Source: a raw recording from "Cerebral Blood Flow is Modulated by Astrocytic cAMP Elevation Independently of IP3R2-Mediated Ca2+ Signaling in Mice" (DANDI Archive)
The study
The authors ask whether raising cAMP in mouse cortical astrocytes changes blood-vessel diameter, and whether this needs calcium release through the IP3 receptor type 2 (IP3R2). Astrocytes express bPAC, a bacterial enzyme that makes cAMP under blue light, delivered by AAV.

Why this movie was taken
It is one of many recordings with different pulse lengths, indicators and control mice; nobody chose it for what it shows. Male mouse, 11 weeks, ketamine-xylazine anaesthesia; the file metadata names an Itpr2 mutant line (the IP3R2 gene), but the caption does not confirm the genotype. One-photon macroscope view of somatosensory cortex from above. Albumin-mScarlet labels plasma, so surface vessels are bright; cAMP and calcium are not shown. Left: fluorescence. Right: smoothed change from the first 18 s (grey none, white brighter, black dimmer, ±5%). Bright lines on both walls mean widening, dark lines narrowing; one of each means movement. Blue light at 18.9-19.1 s; its leak may dim all vessels during the pulse. Clip 0-119.2 s, 150 frames about 0.8 s apart, each averaging four raw frames. Sideways shifts corrected and broad brightness changes divided out, so overall brightness is not informative. Scale not recorded.

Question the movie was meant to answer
Does the diameter of surface vessels change after the blue-light pulse, and if so in which vessels, in which direction, when and for how long?

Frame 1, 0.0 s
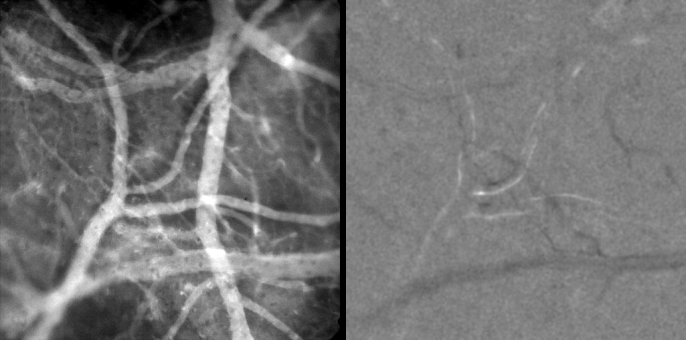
This is the pial circulation on the somatosensory cortex, with albumin-mScarlet filling the plasma. The slender, smooth-walled vessels that join in loops and cross over others are probably arteries, whose ring-like smooth muscle sets their calibre. The broad, mottled trunks passing beneath are probably veins, which have little muscle and mostly follow flow passively. Below the surface, astrocytes wrap penetrating vessels with endfeet and form the glia limitans under the pial vessels, so signals they release can reach mural cells. The pulse at 18.9 s should make bPAC raise astrocytic cAMP; the question is whether muscle tone then changes, and whether that needs calcium release through IP3R2, which this animal may lack.

The pulse has not come yet, but the arterial walls are not at rest. The left artery, the segment below its branch point, the curved connecting branch and the cross-link are each about 1-2% wider than their 18 s average. Their bright edges lie mostly on one side, and dark patches flank the curved branch, so a small displacement is added to the widening. The large trunk, in the same field, is not wider, so a focus change explains this poorly; spontaneous vasomotion, common under anaesthesia, probably does. The lower vein is faintly darker along its whole width, which suggests less plasma signal, perhaps from altered haematocrit, rather than narrowing. Any response must exceed this baseline drift.

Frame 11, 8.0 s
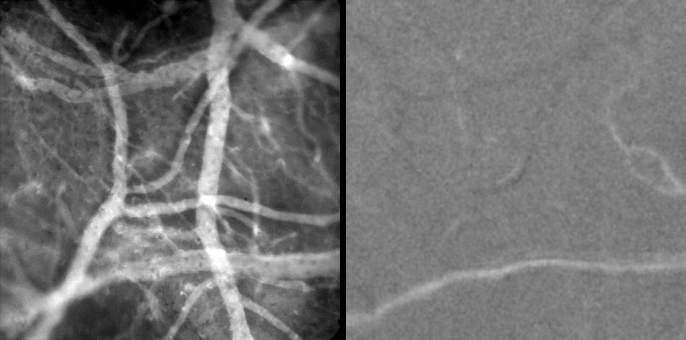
The pulse has still not come, so all of this is spontaneous, and most of it is uneven plasma content rather than a change in calibre. Red cells exclude the albumin-mScarlet, so a brighter lumen probably means fewer red cells there. The lower vein's dark band is replaced from about 5.6 s by a thin bright streak inside its lumen, strongest at 8.0 s, and neither wall is outlined. Blood from different tributaries often flows side by side in veins with little mixing, so one tributary may be delivering plasma-rich blood. The fine looping vessel to the right, darker than its average at several earlier moments, is now brighter along its length, another probable fluctuation in red-cell content.

The arteries have settled. The left artery, curved branch and cross-link lost most of their initial 1-2% of extra width within about 2-3 s and are now within about half a percent of their average, so smooth muscle probably tightened slightly as a small displacement also reversed. The faint light-dark pair now on the curved branch is movement, because one wall goes out as the other comes in. No sustained diameter change precedes the pulse so far.

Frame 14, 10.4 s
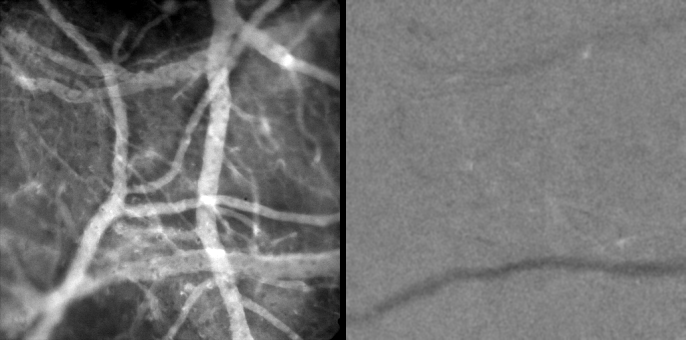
Blood of changing composition is passing through the veins, still before the pulse. In the lower vein the plasma-rich stream gives way to one with less plasma signal, probably richer in red cells. The bright streak fades first at the left end by 8.8 s. Darkening starts there at 9.6 s, while the right end is still near its average, and fills the vein's visible length by 10.4 s. A front travelling along the lumen suggests blood carrying the change from left to right, and fits poorly with a wall change. The dark band follows much the same path as the bright streak, which supports one tributary's blood staying in its own layer. The looping vessel also clears from its upper end first, as a passing plasma-rich bolus would.

The upper vein darkens faintly at 10.4 s, again without paired wall lines. The arteries stay near baseline, and the light-dark pair on the curved branch has gone, confirming brief movement. After the pulse, venous brightness alone will therefore not count as a diameter response.

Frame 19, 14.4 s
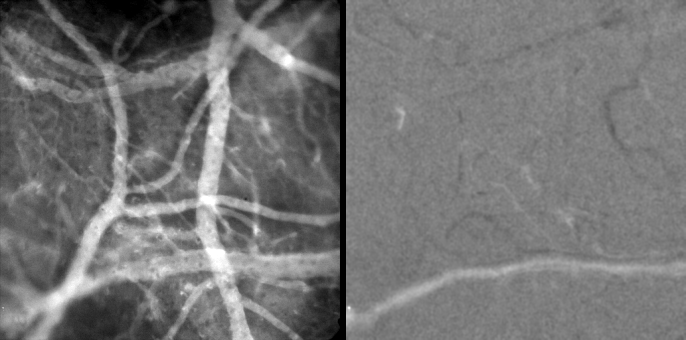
The pulse has still not come, and the venous blood is again changing composition without any arterial response. In the lower vein the red-cell-rich stream thins after 10.4 s. Plasma-rich blood appears faintly in its left part at 13.6 s and occupies a stream along its whole visible length by 14.4 s, supporting left-to-right flow.

A fine diagonal venule shows how the layers form: it brightens from 12.8 s, and at 13.6 s a thin bright line continues from its junction rightward only, along the vein's upper margin. Its plasma is probably entering as its own layer and staying near the wall. Such a line could be mistaken for widening, but it starts at a junction and has no partner on the opposite wall.

In the looping vessel, another plasma-rich bolus strengthens through 12.8 s, peaks in the lower limb at 13.6 s, and is followed by darker blood from above at 14.4 s. The arteries show no sustained paired wall change.

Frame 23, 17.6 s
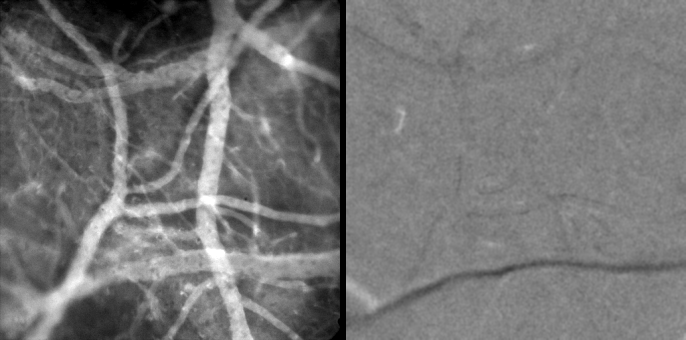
The lower vein is still receiving alternating plasma-rich and red-cell-rich blood before the pulse. The plasma-rich stream peaks at 15.2 s, weakens first upstream at 16.0 s, and is replaced by a darker stream that deepens by 17.6 s. Bright and dark phases each recur about 7 s after their earlier counterparts. Slow upstream vasomotion could vary red-cell distribution at branches, but two cycles cannot establish a rhythm. Plasma-rich blood is now brightening a tributary at the vein's far-left end, a probable source of the layered stream.

In the looping vessel, red-cell-rich blood reaches the lower loop by 15.2-16.0 s and has largely cleared by 17.6 s.

The arteries have narrowed spontaneously. Near 16 s the left artery, the curved branch and the cross-link are about 1% below their average, along nearly the whole length of the left artery and of the cross-link beyond the large trunk. The cross-link walls that were bright at 0 s are now dark, so smooth muscle has probably gone from slightly relaxed to slightly contracted within the baseline. This narrowing precedes bPAC activation, so a later change of 1-2% alone could not be credited to cAMP.

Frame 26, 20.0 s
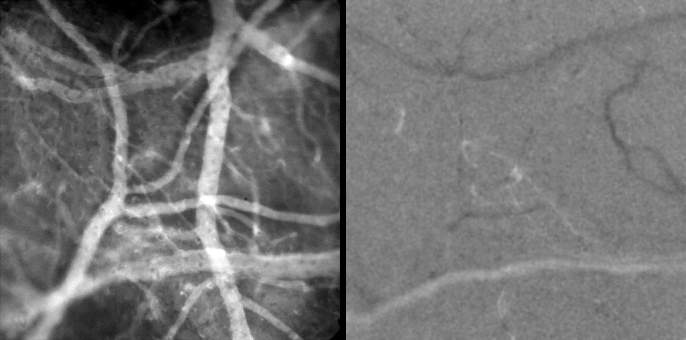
The bPAC pulse has now been delivered, but about a second later no new narrowing or widening can be attributed to it. The cross-link beyond the large trunk and the lower curved branch are regaining the 1% or so they lost near 16 s, a release that began before or around the pulse and so probably belongs to spontaneous vasomotion. The left artery and the segment below its branch point stay slightly narrow. cAMP must build up in astrocytes before any signal reaches smooth muscle, so this early silence does not rule out a response.

The larger changes are in blood composition. The plasma-rich blood seen in the far-left tributary at 17.6 s appears along the lower vein's upper margin by 18.4 s, before the pulse, and brightens through 20.0 s. This strengthens the case for that tributary as the source. The upper vein's darkening also began before the pulse. After it, a small vessel tuft and the diagonal venule draining it brighten, while the looping vessel darkens along its length. These opposite changes resemble earlier passing boluses, so they are probably unrelated to bPAC.

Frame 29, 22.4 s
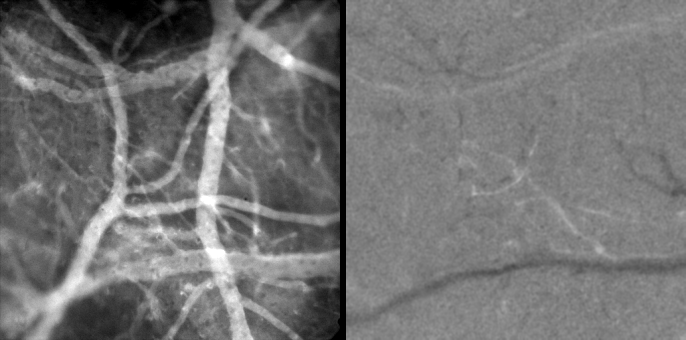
About three seconds after the pulse, some arteries have widened very slightly. The cross-link beyond the large trunk is about 1.4% wider than its average along nearly its whole length, with both walls moved outward, and the lower curved branch is also about 1% wider, although part of its bright edge is displacement. The left artery and its upper branches do not share this, remaining slightly narrow. The widening continues the release that began before or around the pulse and is no larger than the width at 0 s, so a vasomotor rebound is the simplest reading; a fast dilator signal from astrocytes cannot be excluded.

The veins keep exchanging blood of different composition. At 21.6 s a small venule feeds a narrow, red-cell-rich stream into the lower vein, where it hugs the upper margin. By 22.4 s that stream has gone and red-cell-rich blood from upstream darkens the vein along its visible length. Such a sharp dark edge could pass for narrowing, but it continues from a tributary and lasts under a second. Plasma-rich blood from two upper-left tributaries meanwhile enters the upper vein, forming a bright layer beside a darker one; this pair probably reflects layering, not movement.

The tuft and diagonal venule stay plasma-rich. A delayed microvascular response is possible, but the venule also brightened before the pulse.

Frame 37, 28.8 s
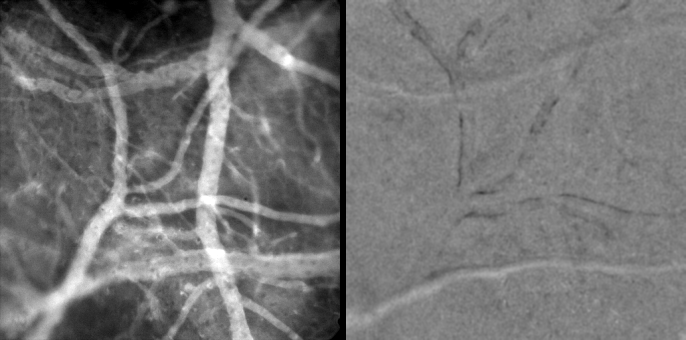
The arteries now appear to be constricting, the first change larger than the baseline swings. The slight widening of the cross-link and lower curved branch is gone by about 26 s; beyond the large trunk, the cross-link's dark and bright walls at 25.6 s are mainly a shift. From 26.4 s, about 7.5 s after the pulse, dark lines strengthen on the left artery; by 28.8 s they also mark its upper branches, the curved branch and the cross-link, and these vessels are about 2-3% narrower than average. On the left artery and curved branch both walls come inward, so narrowing fits better than movement. The large trunk does not change.

Smooth muscle has probably contracted. Arachidonic acid from astrocytes can constrict arterioles after conversion to 20-HETE, though astrocyte signals can also dilate them [PMC4354411]. The contraction also comes about 13 s after the small dip near 16 s, so it may be the next vasomotor swing; nothing here reports cAMP or calcium, and the uncertain genotype leaves IP3R2's role open.

The lower vein still alternates between plasma-rich and red-cell-rich blood, and the looping vessel clears its red-cell-rich bolus by 28.0 s, neither showing narrowing.

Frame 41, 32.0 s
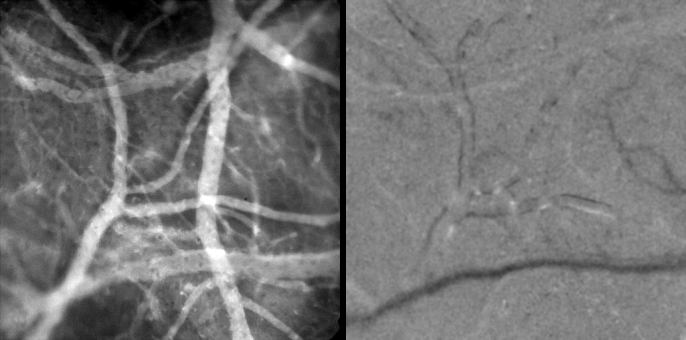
The arterial narrowing peaks near 30 s and is already splitting between branches. At 29.6-30.4 s the curved branch is about 3% narrower than its average, the left artery about 2.5% and the cross-link beyond the trunk about 2%, along nearly their whole lengths. At 32.0 s, about 13 s after the pulse, the left artery and its upper branches still hold that narrowing, with dark lines on both walls between the upper crossing and the branch point. The wider segment below the branch point has narrowed by only about 1%. Paired wall changes strengthen the case for smooth-muscle contraction.

The curved branch and cross-link are relaxing first. The lower curved branch has regained almost all its width by 32.0 s and the upper part about half. Beyond the large trunk, the cross-link's one dark and one bright wall is displacement on top of a nearly recovered width; bright spots where small branches meet suggest local shifting too. The large trunk stays unchanged. So quick a release in some branches suits patchy vasomotion at least as well as an astrocytic signal.

In the lower vein, plasma-rich blood gives way to red-cell-rich blood within about 1.6 s, after the far-left tributary had already darkened. The looping vessel darkens from its upper end, again like a passing bolus.

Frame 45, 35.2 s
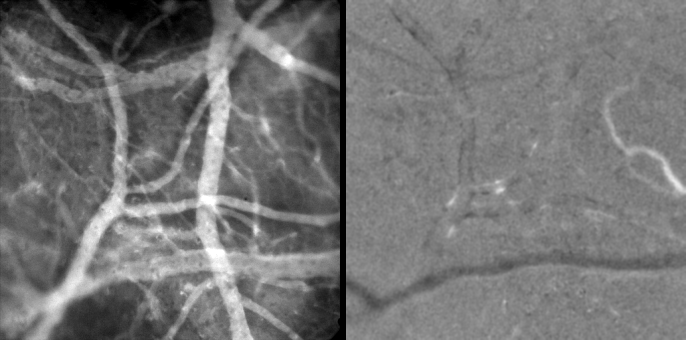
The narrowing now persists only in part of the arterial network. The left artery's dark lines fade from 33.6 s, but it regains only about a third of its lost width and is still about 1.7% narrow at 35.2 s, 16 s after the pulse; its upper branches stay about 2.7% narrow. The curved branch and the cross-link, in contrast, have returned to their average width or slightly beyond, the lower curved branch by about 1%. Smooth muscle has therefore relaxed in the connecting branches while keeping tone in the left artery, which suggests local vasomotion superimposed on a more lasting change.

The curved branch and the artery's branch point carry short bright edges, some beside dark ones, so local shifting adds to the small widening there. The cross-link's light-dark pair beyond the large trunk also weakens, as its displacement reverses. The large trunk shows no clear wall change.

In the looping vessel, red-cell-rich blood clears from the upper end by 32.8 s, and a plasma-rich bolus follows from that end at 33.6 s, filling both limbs by 34.4 s. The far-left tributary darkens again from 33.6 s, probably sustaining the lower vein's red-cell-rich stream.

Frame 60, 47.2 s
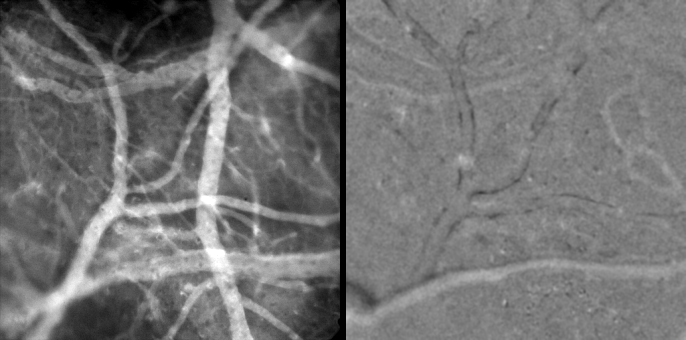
A second, broader arterial constriction is building, now about 28 s after the pulse. The left artery's dark lines persist faintly through 36.8-39.2 s, so its earlier relaxation was only partial. They strengthen from 41.6 s, and the curved branch darkens along its length by 43.2 s. By 47.2 s the curved branch is about 3% narrower than its average, the left artery about 2.5%, and the segment below the branch point about 1.7%, while the bright edges near there have largely gone. The cross-link has joined beyond the trunk, about 2% narrower, though its lines look partly one-sided. Displacement explains this poorly; smooth muscle has probably contracted across the connected network. The large trunk still shows no clear wall change.

A slowly building astrocyte-derived constrictor fits, but two waves of narrowing also fit slow vasomotion. Whether this outlasts the first will help decide.

Plasma-rich blood fills much of the lower vein by 47.2 s while the far-left tributary stays dark, so that tributary cannot be the only source. The upper veins brighten too, and the looping vessel keeps alternating.

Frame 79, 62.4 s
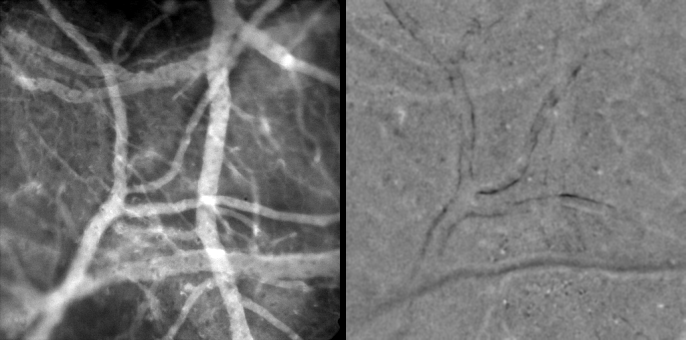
The arterial constriction is now sustained: about 43 s after the pulse, the left artery is still some 2-3% narrower than its average, with dark lines on both walls and no return to baseline in between. It has already outlasted the first phase, which weighs against two similar vasomotion cycles; the earlier easing may have been a partial relaxation within one longer response. The segment below the branch point narrows more clearly from 49.6 s, reaching about 2.5%, with both walls dark to its lower reaches, so smooth muscle has probably raised its tone across connected segments. Persistent astrocytic signalling would fit, but slow drift in tone remains possible.

Other branches are less uniform. The curved branch is about 3% narrower, although its upper lines weaken briefly at 60.0 s; near the branch point its strongest line marks mainly one wall, so some shift is added. Beyond the large trunk, the cross-link has eased to about 1% narrow, and its dark-bright pair at 62.4 s is mostly displacement. The trunk shows no clear wall change.

The lower vein keeps switching between plasma-rich and red-cell-rich blood within seconds, unlike the steady arterial lines.

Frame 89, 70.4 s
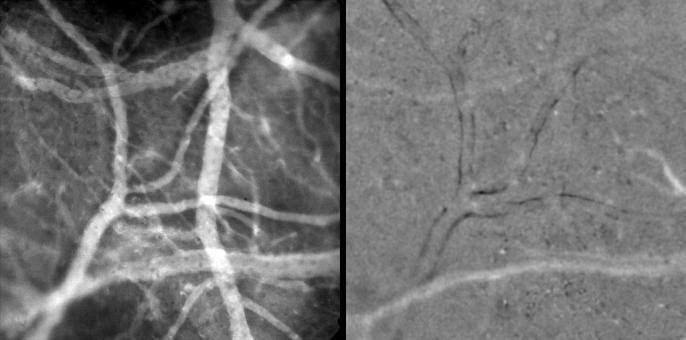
The arterial constriction is holding and deepening about 51 s after the pulse. The left artery keeps dark lines on both walls and is now about 3.5% narrower than its average, and the segment below the branch point about 3%. The cross-link beyond the large trunk now narrows with them. Its bright lower edge shrinks through 64.8 s and is largely gone by 66.4 s, then dark segments appear on that wall farther along while the upper wall stays dark, and its width falls from about 1% to 2-3% below average. The curved branch remains about 3-4% narrow, a brief bright patch at its bend being too local to count as dilation. Smooth muscle is probably still raising its tone, although slow drift is not excluded; the trunk shows no clear wall change.

The lower vein still follows its inflow. Red-cell-rich blood in the far-left tributary at 64.0 s advances along the vein by 66.4 s, while a venule joining from below lays a plasma-rich layer along the lower margin, rightward only. Plasma-rich blood then fills much of the vein by 70.4 s. In the looping vessel, a plasma-rich bolus passes from upper to lower limb between 68.0 and 70.4 s.

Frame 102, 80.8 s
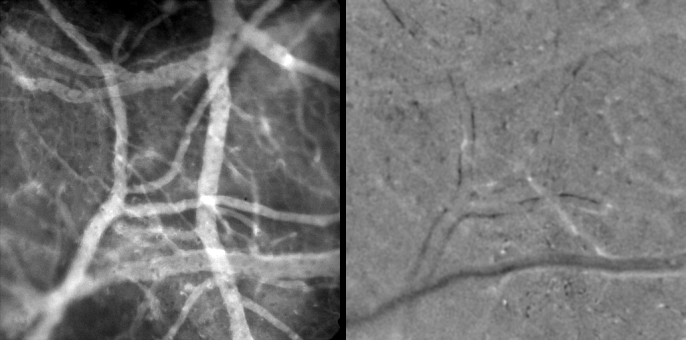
The arterial constriction reaches its deepest point in the left artery while other branches start to relax, about 54-62 s after the pulse. The left artery is about 5% narrower than its average at 79-80 s, along its whole measured length, and the segment below its branch point about 3.5%; at 80.8 s their lines fade, so a release may be starting. The upper curved branch and the cross-link beyond the trunk turn earlier: both are narrowest near 73 s, then regain about half or more of that loss by 80 s. The lower curved branch stays about 3% narrow. Its bright spot near the branch point at 72.0-75.2 s is therefore probably local shifting, and the cross-link's returning bright lower edge fits its widening plus a shift. Smooth muscle is relaxing branch by branch rather than all at once.

Plasma-rich blood brightens the diagonal venule and finer neighbours from 75.2 s. One fine vessel crosses the left artery, making a bright spot that is not dilation. In the lower vein, plasma-rich blood peaks at 79.2 s, while the far-left tributary has already darkened; red-cell-rich blood then fills the main stream by 80.8 s, supporting that tributary as one source.

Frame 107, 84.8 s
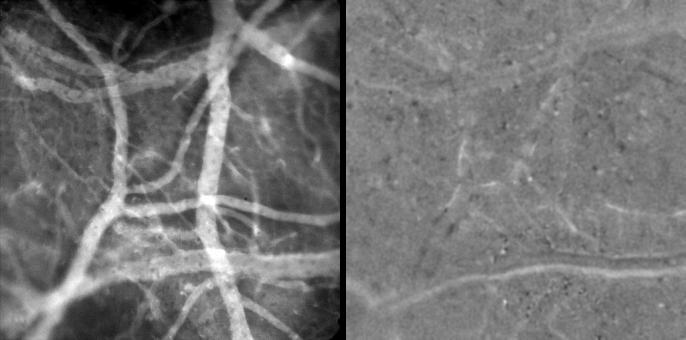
The arteries relax abruptly, releasing the long constriction about 63-65 s after the pulse. The left artery recovers from about 5% narrow to its average width within some 4 s, and the curved branch, cross-link and upper branches release within about a second of it. The segment below the branch point releases at the same time but only partly, staying about 2% narrow, so its faint lines remain at 84.8 s. Loss of lines on differently oriented branches fits falling smooth-muscle tone better than a sideways shift, and the unchanged large trunk argues against focus.

Some branches overshoot. Near 83-85 s the upper curved branch and the cross-link beyond the trunk are about 2% wider than average along most of their length, and the lower curved branch about 4%, although plasma-rich venules crossing there could inflate that value. The left artery and the near part of the cross-link only reach baseline. Waning astrocytic drive could permit this, but the speed and overshoot favour a vasomotor swing.

The lower vein's red-cell-rich stream is darkest at 81.6 s, then thins into a core with bright margins. This resembles widening, but the upper layer starts at the diagonal venule and the lower becomes continuous with the plasma-rich far-left tributary by 84.8 s. A plasma-rich bolus fills the looping vessel at 81.6-83.2 s and clears from its upper end.

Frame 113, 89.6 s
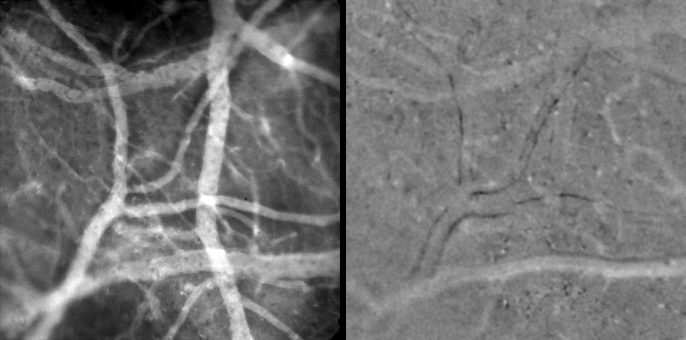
The arteries are constricting again after a release of only a few seconds. Narrowing returns from about 86.4-87.2 s on the left artery, curved branch, cross-link and the segment below the branch point, and lines are sharp across the network by 88.0-89.6 s, about 70 s after the pulse. By then the upper curved branch is about 4% narrower than its average, the left artery and lower curved branch about 2.5%, the cross-link about 2% and the segment below the branch point about 3%. Both walls come inward on the left artery, even though one line looks darker, so smooth muscle has probably contracted. The large trunk has faint dark edges on both walls at 89.6 s, but its change is only a fraction of a percent. Such a quick release and return favours vasomotion more than one smoothly decaying astrocytic signal, although vasomotion could ride on raised tone.

The lower vein's red-cell-rich core disappears by 87.2-88.0 s, and plasma-rich blood broadens afterward. The looping vessel passes red-cell-rich blood at 85.6 s, then a plasma-rich bolus from its upper end at 88.8-89.6 s.

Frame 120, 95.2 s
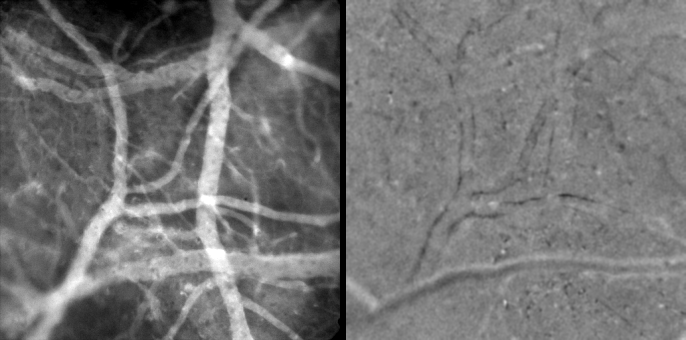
The arterial constriction is holding about 76 s after the pulse. Dark lines mark both walls of the left artery more evenly by 95.2 s, where it is about 2.5% narrow, while its upper branches darken too and the segment below the branch point and the upper curved branch stay about 3-3.5% narrow. On the large trunk, faint lines on both sides become more distinct from 92.8 s, but they amount to less than 1% and have built up slowly, so slight narrowing and drift cannot be told apart there. Smooth-muscle tone has risen again across the smaller arteries, so the release near 83 s looks like a brief interruption. That fits vasomotion riding on a sustained drive. Beyond the trunk, the cross-link again has a bright lower edge at 92.8-94.4 s, where it eases briefly with some displacement added.

In the lower vein, plasma-rich blood returns by 93.6-94.4 s. At 95.2 s the plasma-rich far-left tributary continues as the upper layer, while red-cell-rich blood lies below. This light-dark pair mimics movement but is probably layered inflow. The looping vessel's plasma-rich bolus peaks at 91.2 s and has cleared by 92.8 s.

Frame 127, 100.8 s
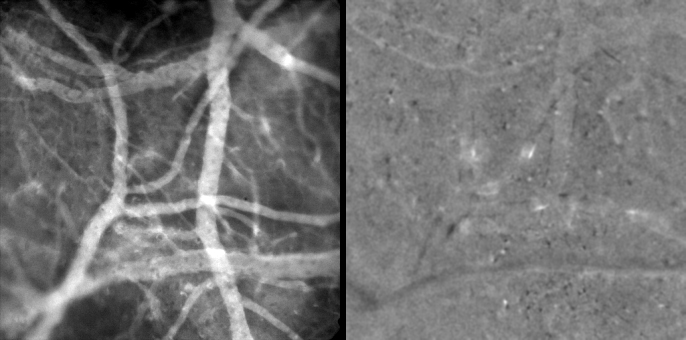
The arteries are relaxing again, about 80-82 s after the pulse. Dark lines stay sharp on both walls of the left artery, and along the curved branch and cross-link, through 96.8-97.6 s, then weaken by 99.2 s and are mostly gone by 100.8 s. As near 83 s, the segment below the branch point releases together with the others but only partly, so its lines remain. Smooth muscle has probably lost tone across the network. The two rapid releases are centred about 19 s apart, which strengthens the case for vasomotion, possibly on a raised baseline tone; they fit poorly with one steady astrocytic drive. Bright patches on the curved branch and cross-link, and beside the left artery, are short and local; the lower curved branch is about 1% wider than average, but the left artery is only just back to baseline, so shifting probably adds to a small widening.

In the lower vein, the layered streams clear from the left by 96.8 s. A plasma-rich venule from below then lays its layer along the lower margin, downstream only. The far-left tributary turns red-cell-rich by 100.8 s, as does the vein beyond it.

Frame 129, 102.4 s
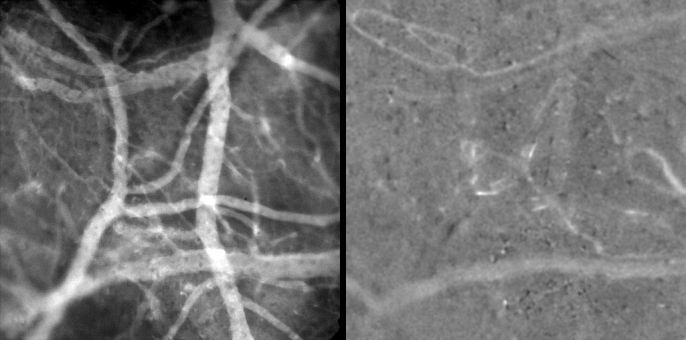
The arteries stay relaxed about 83 s after the pulse, and several now pass slightly beyond their baseline width. The left artery and the cross-link beyond the trunk are about 1% wider than average, the lower curved branch about 3-4%, and the upper curved branch about 1%, with bright edges sharpest at the bend and lower end. The widening is patchy and small vessels cross there, so its size is uncertain, but the cross-link widens along its whole measured length while the large trunk does not, which fits relaxed smooth muscle better than focus. The segment below the branch point loses most of its dark lines by 102.4 s yet stays nearly 2% narrow.

Plasma-rich blood replaces the lower vein's red-cell-rich stream by 101.6 s, and the far-left tributary brightens with it. The diagonal venule fills toward its junction between 101.6 and 102.4 s, then lays a thin layer along the vein's upper margin, downstream only. Plasma-rich blood also reaches the upper vein's tributaries, while a bolus in the looping vessel moves from upper to lower limb. Arterial relaxation could have redistributed red cells in several territories together, but similar boluses passed before the pulse.

